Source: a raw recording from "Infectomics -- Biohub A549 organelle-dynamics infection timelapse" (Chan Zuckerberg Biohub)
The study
The archive films live A549 human lung adenocarcinoma cells carrying fluorescent reporters, in 3D over time on a combined label-free and light-sheet microscope, to follow organelles with and without flavivirus infection. With this marker there are 45 Zika fields (five wells) and 9 uninfected control fields (one well).

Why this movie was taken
It is one of the Zika fields (MOI 5), not chosen for what it shows. Left panel: light-sheet fluorescence, green = SEC61B (endoplasmic reticulum), magenta = pAL17 (viral infection reporter). From general knowledge, not the record, such sensors are anchored in the endoplasmic reticulum and move into the nucleus once the viral protease cuts them. Right panel: label-free phase of the same field, one plane. 0.260 µm per pixel; 57 frames, 30 min apart, 5 h to 33 h after infection (taking the archive's hours post perturbation as the first frame). Nine frames are empty and shown black. Fluorescence is a projection that may not span the cells' whole depth, shown at gamma 0.7 with fixed contrast; the brightest parts can saturate. Bleaching, drift and focus are uncorrected.

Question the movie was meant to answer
Do the reporter's distribution, the endoplasmic reticulum and cell shape change over this period, when, and in which cells?

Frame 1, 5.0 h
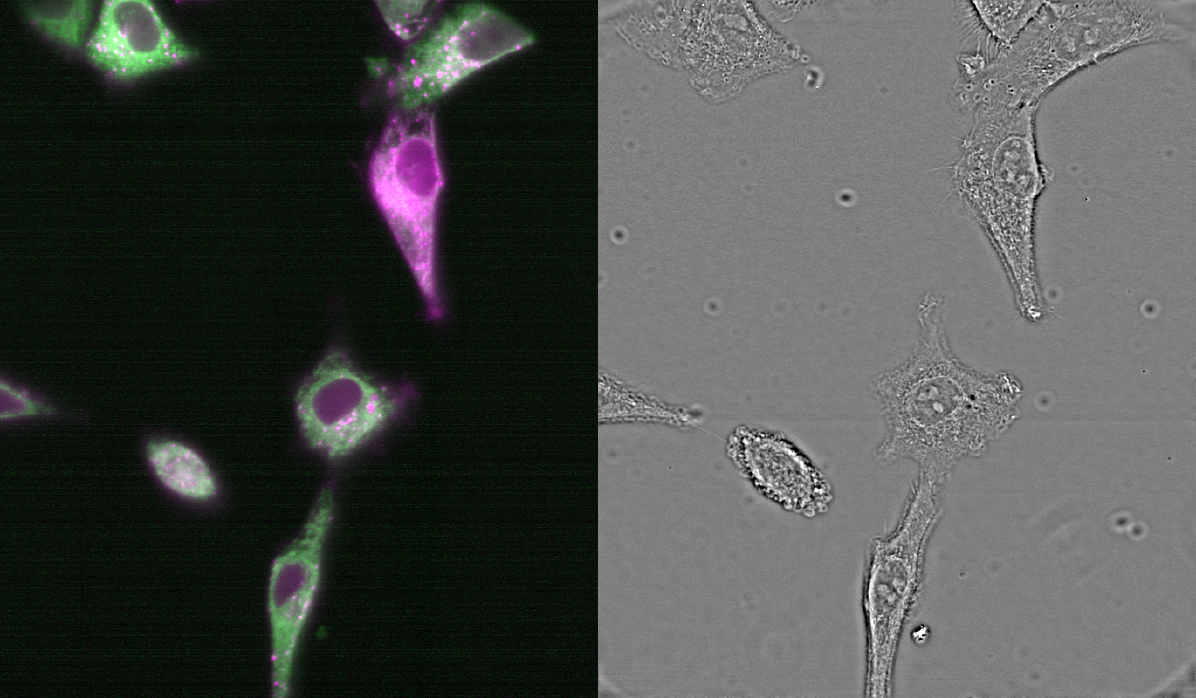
These A549 cells carry SEC61B, a subunit of the translocon through which the ER threads new membrane and secreted proteins, so its signal maps the ER. Zika virus depends on this membrane: its RNA is translated there into one polyprotein, the viral NS2B-NS3 protease helps cut it up, and in other work replication takes place in pockets of remodelled ER. If pAL17 works like similar sensors, protease activity should release it from the ER into the nucleus. The film therefore asks when each cell makes active protease, and whether ER and shape changes follow.

At 5 h, most cells are spread, with ER filling the cytoplasm and surrounding clear oval nuclei; phase shows intact nucleoli. pAL17 lies in the cytoplasm and in bright puncta, perhaps lysosomes or reporter aggregates. Reporter level varies greatly: the elongated upper cell has far more than its neighbours, yet its cytoplasm remains brighter than its nucleus. Several nuclei already hold diffuse pAL17, conspicuous partly because SEC61B is excluded there. This could be uncut background, out-of-focus signal or early cleavage, so the test is whether it rises relative to the cytoplasm. One compact, rough-edged cell is poorly spread, but one frame cannot say whether it is stressed, rounding or respreading.

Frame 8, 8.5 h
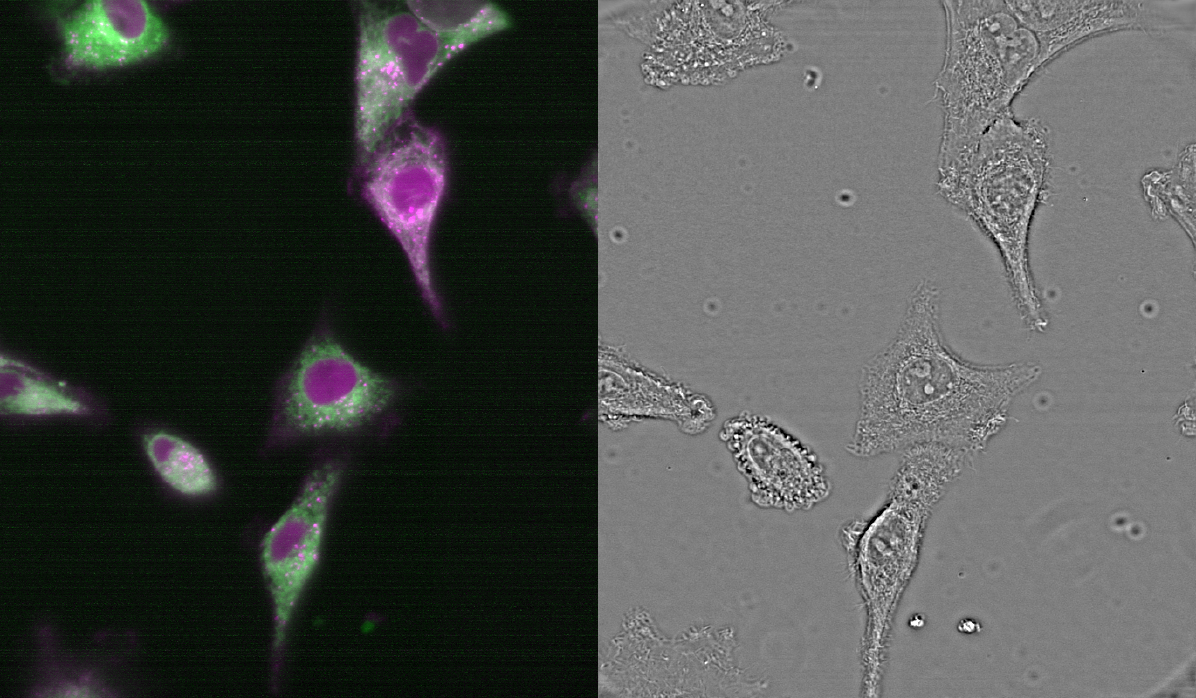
Active viral protease is probably beginning to release pAL17 from the ER in several cells. In the central cell, nuclear pAL17 rises by about half between 6.5 and 8.5 h while its cytoplasm loses reporter, so the nuclear-to-cytoplasmic ratio climbs from about 1 to 2.2 as the surrounding ER keeps its mesh. The spindle cell below it follows about an hour later, reaching 1.5. In the high-reporter upper cell, cytoplasmic pAL17 falls as its nucleus holds or brightens, so the two are now much closer in level. Bleaching or a drop in expression alone should not favour the nucleus like this, and in uninfected fields of this experiment nuclei carry dim pAL17 too, but typically stay below their cytoplasm. That makes slow leakage of uncut reporter unlikely and cleavage the best reading. If so, incoming genomes have already been translated, well before any obvious damage.

SEC61B shows no lasting collapse or clumping. Spread cells keep extending and retracting processes, and others crawl into view, so adhesion and motility persist. The compact cell stays poorly spread, but its pAL17-containing nucleus becomes distinct from 7.5 h, perhaps simply because it came into focus or turned.

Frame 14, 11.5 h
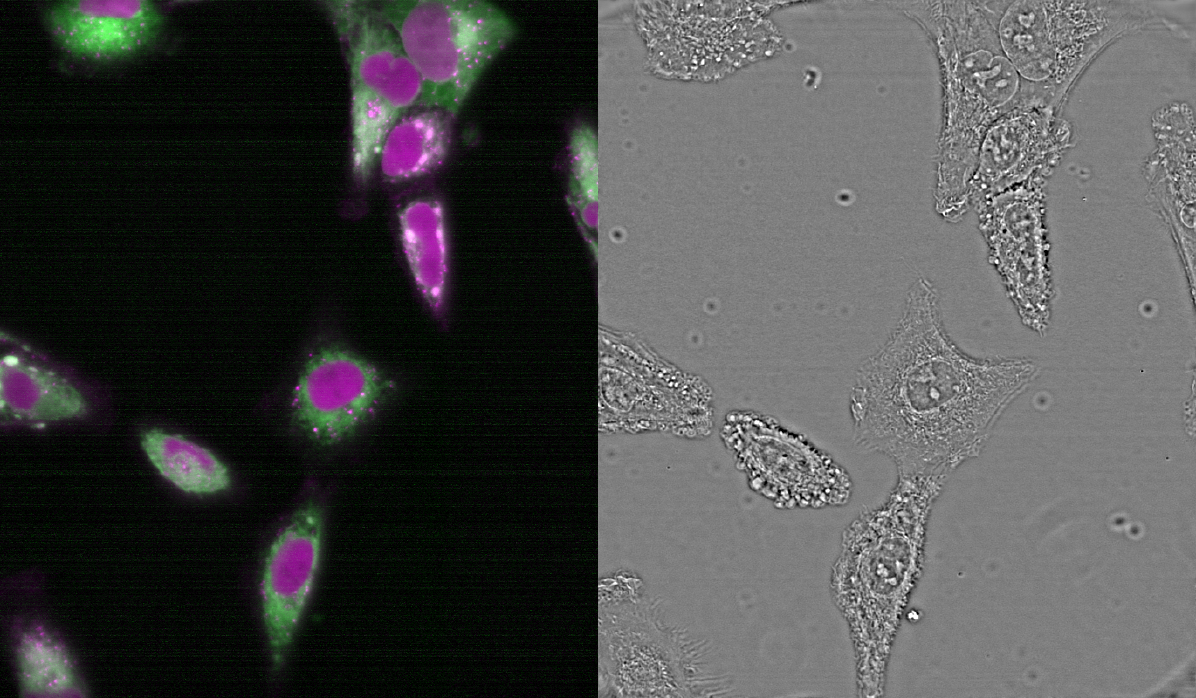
The high-reporter upper cell completes mitosis between 8.5 and 9.5 h, so whatever the virus is doing at this stage has not blocked division. By 9.5 h it has become two rounded daughters without distinct nuclei, pAL17 spread through each and the lower one keeping the mother's tapered process. By 10 h nuclei have re-formed with nucleoli, and pAL17 then concentrates in them until they outshine most of the cytoplasm. After divisions in an uninfected field, re-formed nuclei regain only a dim signal and stay below their cytoplasm, so these daughters probably inherited, or keep making, a soluble cleaved form that is imported. This strengthens the case for protease activity without proving it.

From 10.5 h both daughters build bright clumps of SEC61B and pAL17 beside the nucleus, and the cell at the left edge gains bright spots. These may be early ER remodelling or aggregated reporter; crowding of ER in the still poorly spread daughters could contribute. The central cell's ER stays a mesh around a bright nucleus, now about four times its cytoplasm. The compact cell blebs but persists, and its nuclear signal fades and returns, favouring turning or focus over a steady rise.

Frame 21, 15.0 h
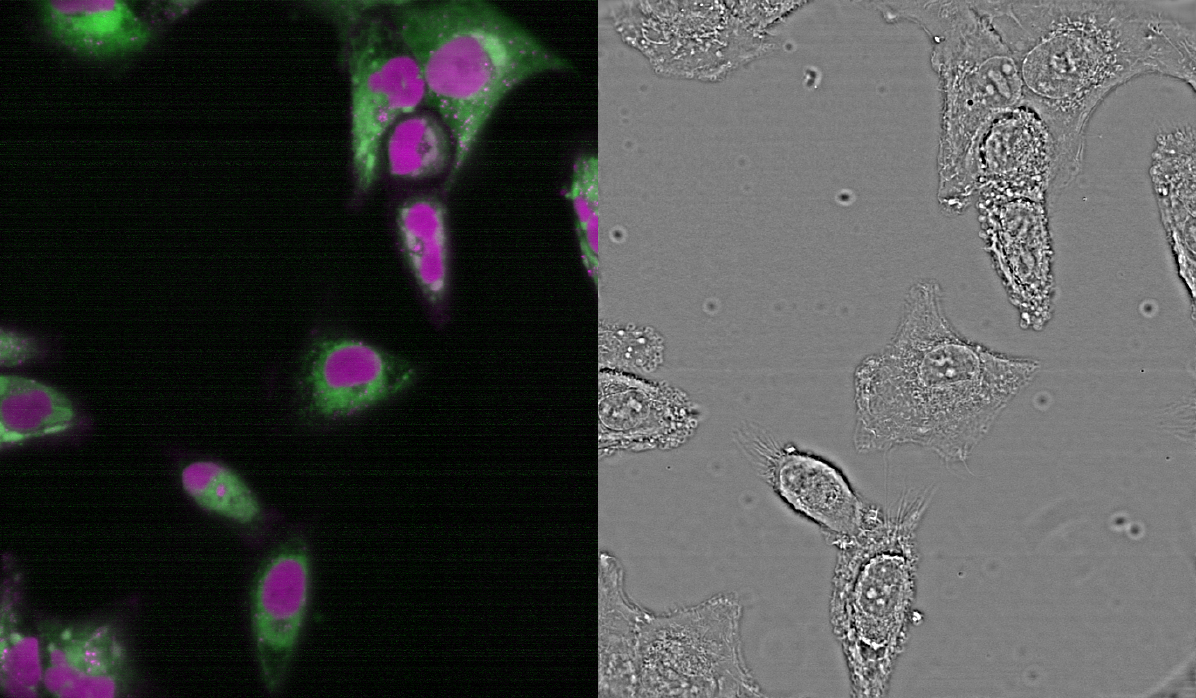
By 15 h pAL17 is nuclear in nearly every cell whose nucleus is visible, typically three or more times its cytoplasm, so protease activity now looks widespread, and ER reorganisation is probably following in some cells. In the spread cell above the daughters, SEC61B gathers from about 12 h into a patch pressed against one side of the nucleus. In the spindle cell, vacuoles open around the nucleus at 13.5 h, and SEC61B then condenses into a cap beneath the nucleus by 15 h. Flaviviruses are known to concentrate ER into perinuclear replication compartments (PMC10754076), which these could be, though a crowded Golgi-side ER could look similar. The central cell keeps its mesh while its peripheral pAL17 puncta thin out, so nuclear reporter can precede ER change by hours.

The daughters still have not spread. The upper one rounds up, its nucleus confined to one side by a mass of ER-rich cytoplasm, and the lower one's nucleus becomes constricted. Their bright clumps from 11.5 h have dimmed, so those were at least partly transient.

The compact cell's nucleus, indistinct at 12.5 h, is clear again by 13 h and lies at one end. By 15 h the cell has shortened, lost most blebs, left retraction fibres and touches its neighbour: still contractile, not dead.

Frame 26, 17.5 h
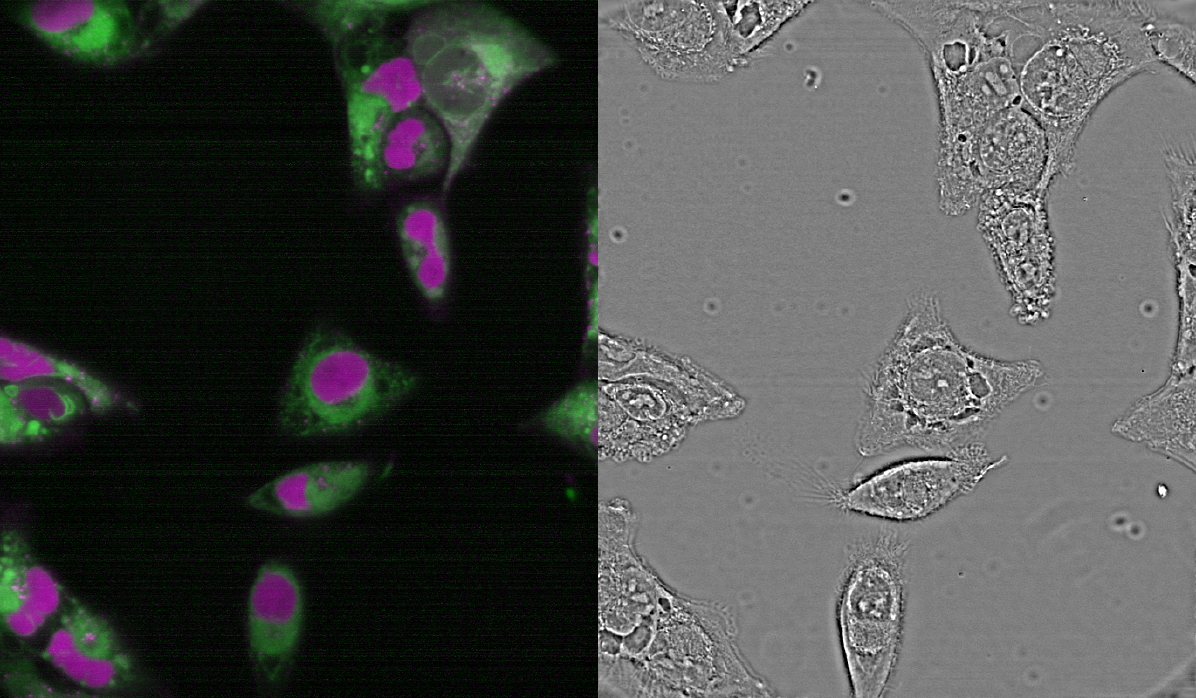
Infection damage is probably now reaching the nuclear barrier in one cell. In the spread cell above the daughters, nuclear pAL17 drops to about half between 15 and 16 h and to little more than a third by 17.5 h, while its cytoplasm gains reporter. The nucleus keeps its outline, so this is not mitosis. More likely the envelope has become leaky or import has failed; in other work the Zika NS2B-NS3 protease cuts nucleoporins (PMC7354628), though cell-death proteases can too. Neighbouring nuclei stay bright, arguing against bleaching.

Vacuoles come and go. The spindle cell's shrink from 16 h and are almost gone by 17 h, leaving a dense SEC61B cap under its nucleus. Others appear in the daughters' left-hand neighbour from 16.5 h and around the central cell's nucleus from 17 h, with similar spaces in cells at the top and lower left. The left-edge cell forms SEC61B-lined loops and globules beside its nucleus, so some vacuoles may be swollen ER, as in Zika-induced vacuolation (PMC6971992). In a lower-left cell the nucleus is already bent into a crescent around a rounded SEC61B mass by 16.5 h. The central cell's ER is otherwise still a mesh, densest beside the nucleus.

The upper daughter flattens as its nucleus becomes lobed; the lower stays compact. The compact cell elongates and separates from its neighbour, still motile.

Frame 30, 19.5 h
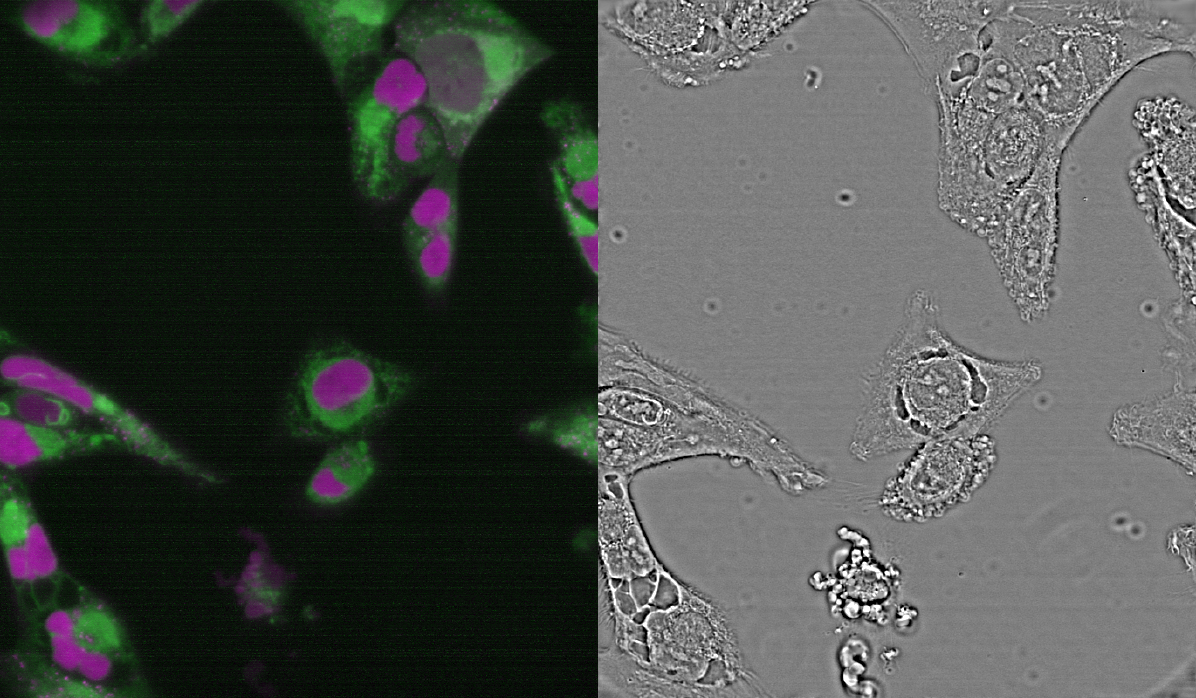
Death begins here, abruptly and in one cell. The spindle cell below the compact cell is spread at 18 h, with nucleoli, nuclear pAL17 and a dense SEC61B cap beneath its nucleus. By 18.5 h it has shrunk around a small nucleus that still holds reporter and thrown out large blebs; by 19 h pAL17 fills the blebs and no nucleus is distinct, and by 19.5 h fragments remain. This looks like apoptosis, though rupture may follow. Its vacuoles had already shrunk away, at least 90 minutes earlier, and it had less nuclear reporter than its neighbours, so neither current vacuoles nor a high reporter level predicts death here.

Elsewhere vacuolation peaks: the central cell's vacuoles merge into long crescents around the nucleus by 18-18.5 h, while its ER stays densest around the nucleus. In the lower-left cells, thin SEC61B strands separate enlarging vacuoles, supporting an ER link.

The right-edge cell contracts and blebs; the compact cell's blebs come and go. In the cell above the daughters, nuclear pAL17 stays below half its 15 h level, close to its cytoplasm, with no clear recovery. A left-edge cell still extends a process, and the lower daughter flattens despite its bilobed nucleus.

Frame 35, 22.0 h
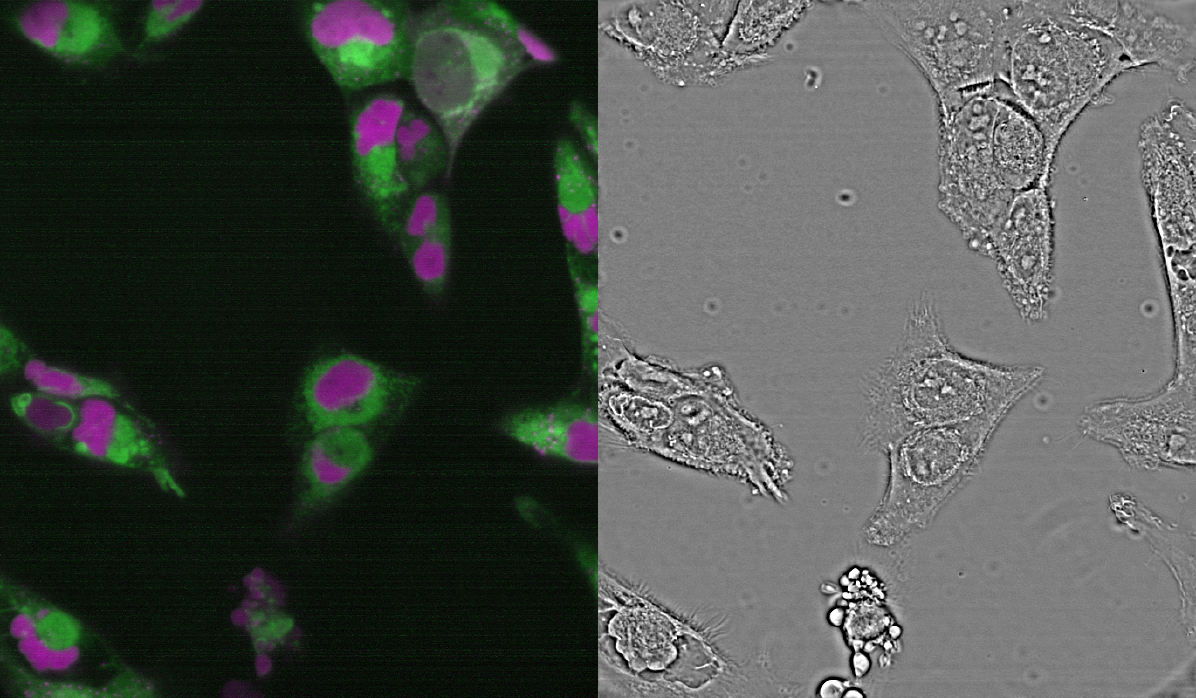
Vacuolation and blebbing prove reversible here, so neither commits a cell to death. The central cell's perinuclear vacuoles narrow from 19.5 h, leave only thin crescents at 20.5 h and a small remnant at 21 h, and are gone by 21.5 h, as SEC61B refills the space with ER. So gradual a loss makes a focus shift alone unlikely. The fluid was probably resorbed or the compartments fused elsewhere. The compact cell develops similar gaps around 20.5-21 h, then loses its blebs and spreads with a tail by 22 h. The right-edge cell also smooths and elongates.

ER reorganisation lasts longer. In the daughters' left-hand neighbour, SEC61B globules scattered through the cytoplasm gather into one mass against the nucleus by 21-22 h, resembling the converging ER clusters seen as Zika replication compartments form (PMC10754076). In the compact and lower-left cells, a rounded SEC61B-rich mass still indents the pAL17-filled nucleus, consistent with, but not proof of, such a compartment. The left-edge cell retains its ER loops while its long process retracts.

In the cell above the daughters, nuclear pAL17 stays low, so no recovery of import is evident. The upper daughter's nuclear signal dims. The dead cell keeps pAL17-filled blebs.

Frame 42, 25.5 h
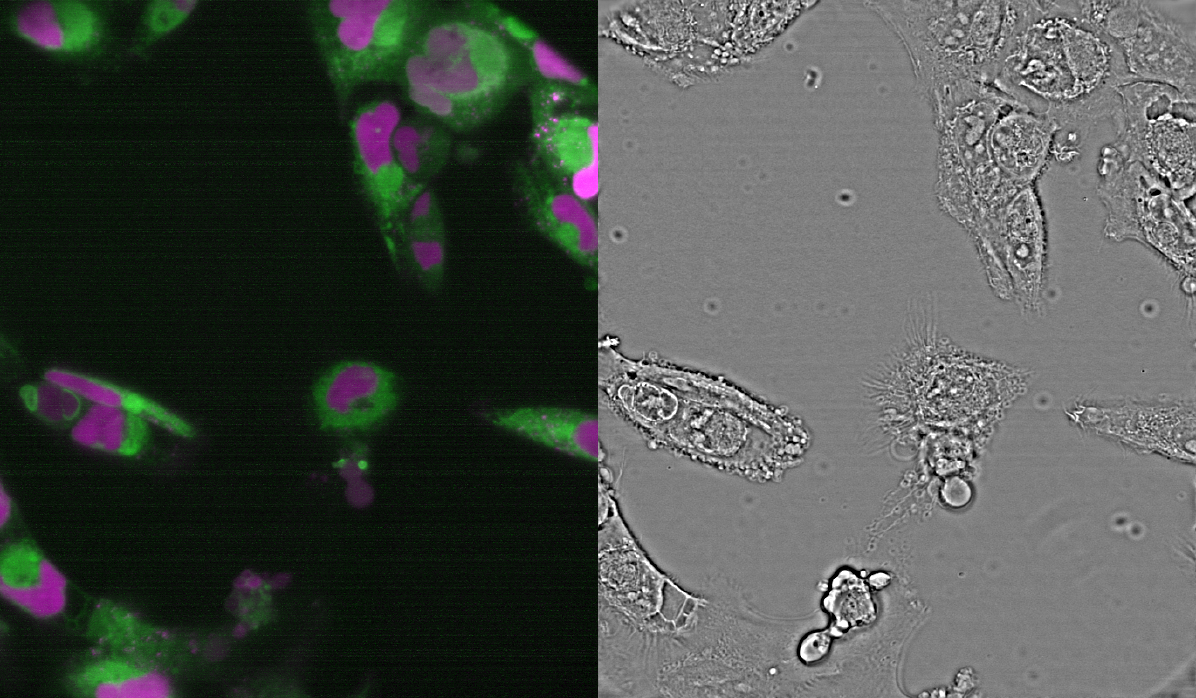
The compact cell dies abruptly, an hour or two after recovering its spread shape. At 23 h it still has a tail, nuclear pAL17 and the rounded ER mass. By 23.5 h it has collapsed against the central cell, its nucleus no longer distinct, leaving retraction fibres. SEC61B is then reduced to a few bright globules while pAL17 pools in a swelling bleb. This resembles apoptosis, perhaps followed by membrane failure. The ER mass preceded death but does not predict its timing, as similar masses persist in living cells.

The central cell is deteriorating more slowly. Between 23.5 and 25.5 h its nucleus shrinks by about a quarter, from roughly 170 to 130 µm², and loses over a third of its pAL17 intensity, while the cell draws in its edges and leaves fine fibres. The nucleus becomes notched from 25 h on its ER-rich side. Nuclear condensation or early leakage could explain this, as could pressure from the ER.

In the cell above the daughters, nuclear pAL17 rises again from about 23 h, to a little over half its 15 h level, as its cytoplasm loses reporter and the nucleus becomes lobed. Import has therefore partly recovered, and barrier loss was probably partial. The left-edge cell keeps its ER loops, showing how long-lived such remodelling can be.

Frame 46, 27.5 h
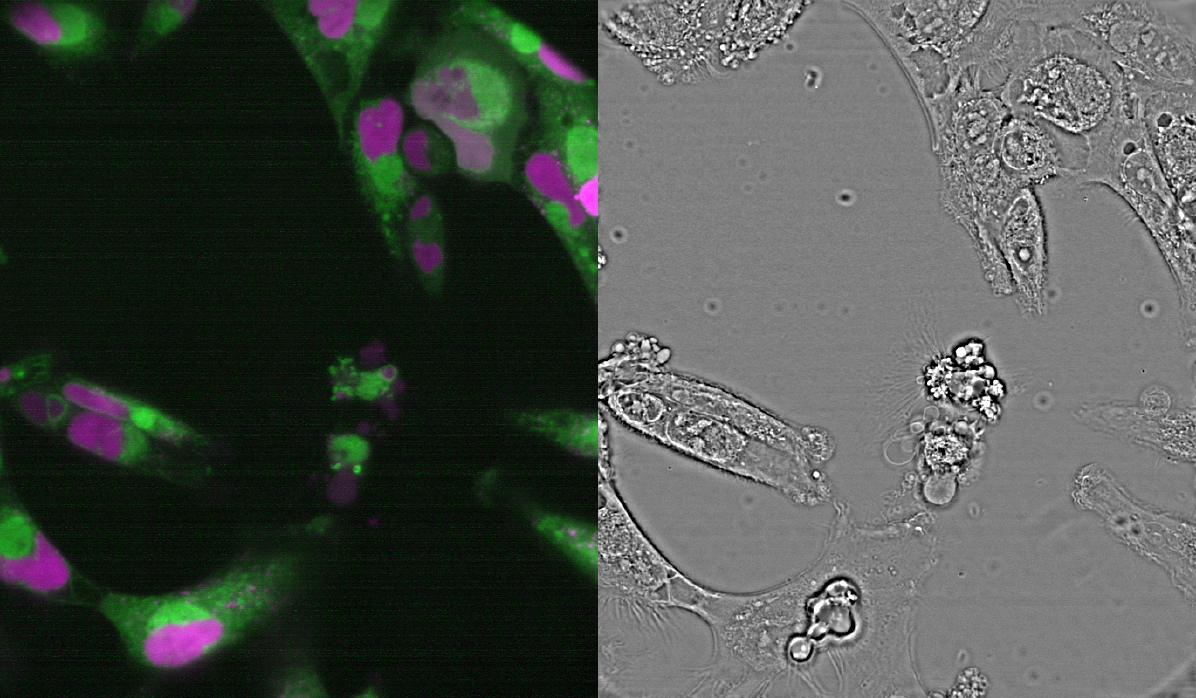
The central cell dies within one 30-minute interval, after two hours of slower decline. At 25.5 h it was attached, with a shrunken, notched but still pAL17-filled nucleus and continuous ER. By 26 h it has shrunk and thrown out a chain of blebs, and nuclear pAL17 is gone. SEC61B then breaks into granules and clumps while faint pAL17 persists in blebs, fitting apoptosis followed by leakage of soluble reporter. A pAL17-filled sphere without evident ER appears near the right-edge cell at 26 h, probably a shed bleb. The nuclear notching and dimming were thus probably a prelude to death rather than entry into the longer-lived ER state.

Comparable infection signs do not set one timetable. The lower-left cell advances a broad lamella beneath the old spindle-cell corpse despite strong nuclear pAL17 and an ER mass. The cell above the daughters spreads too, a smooth pAL17-filled lobe lengthening from its nucleus around the ER mass, so partial barrier loss was survivable. The left-edge ER loop persists, now closed around pAL17, perhaps a nuclear lobe wrapped by ER.

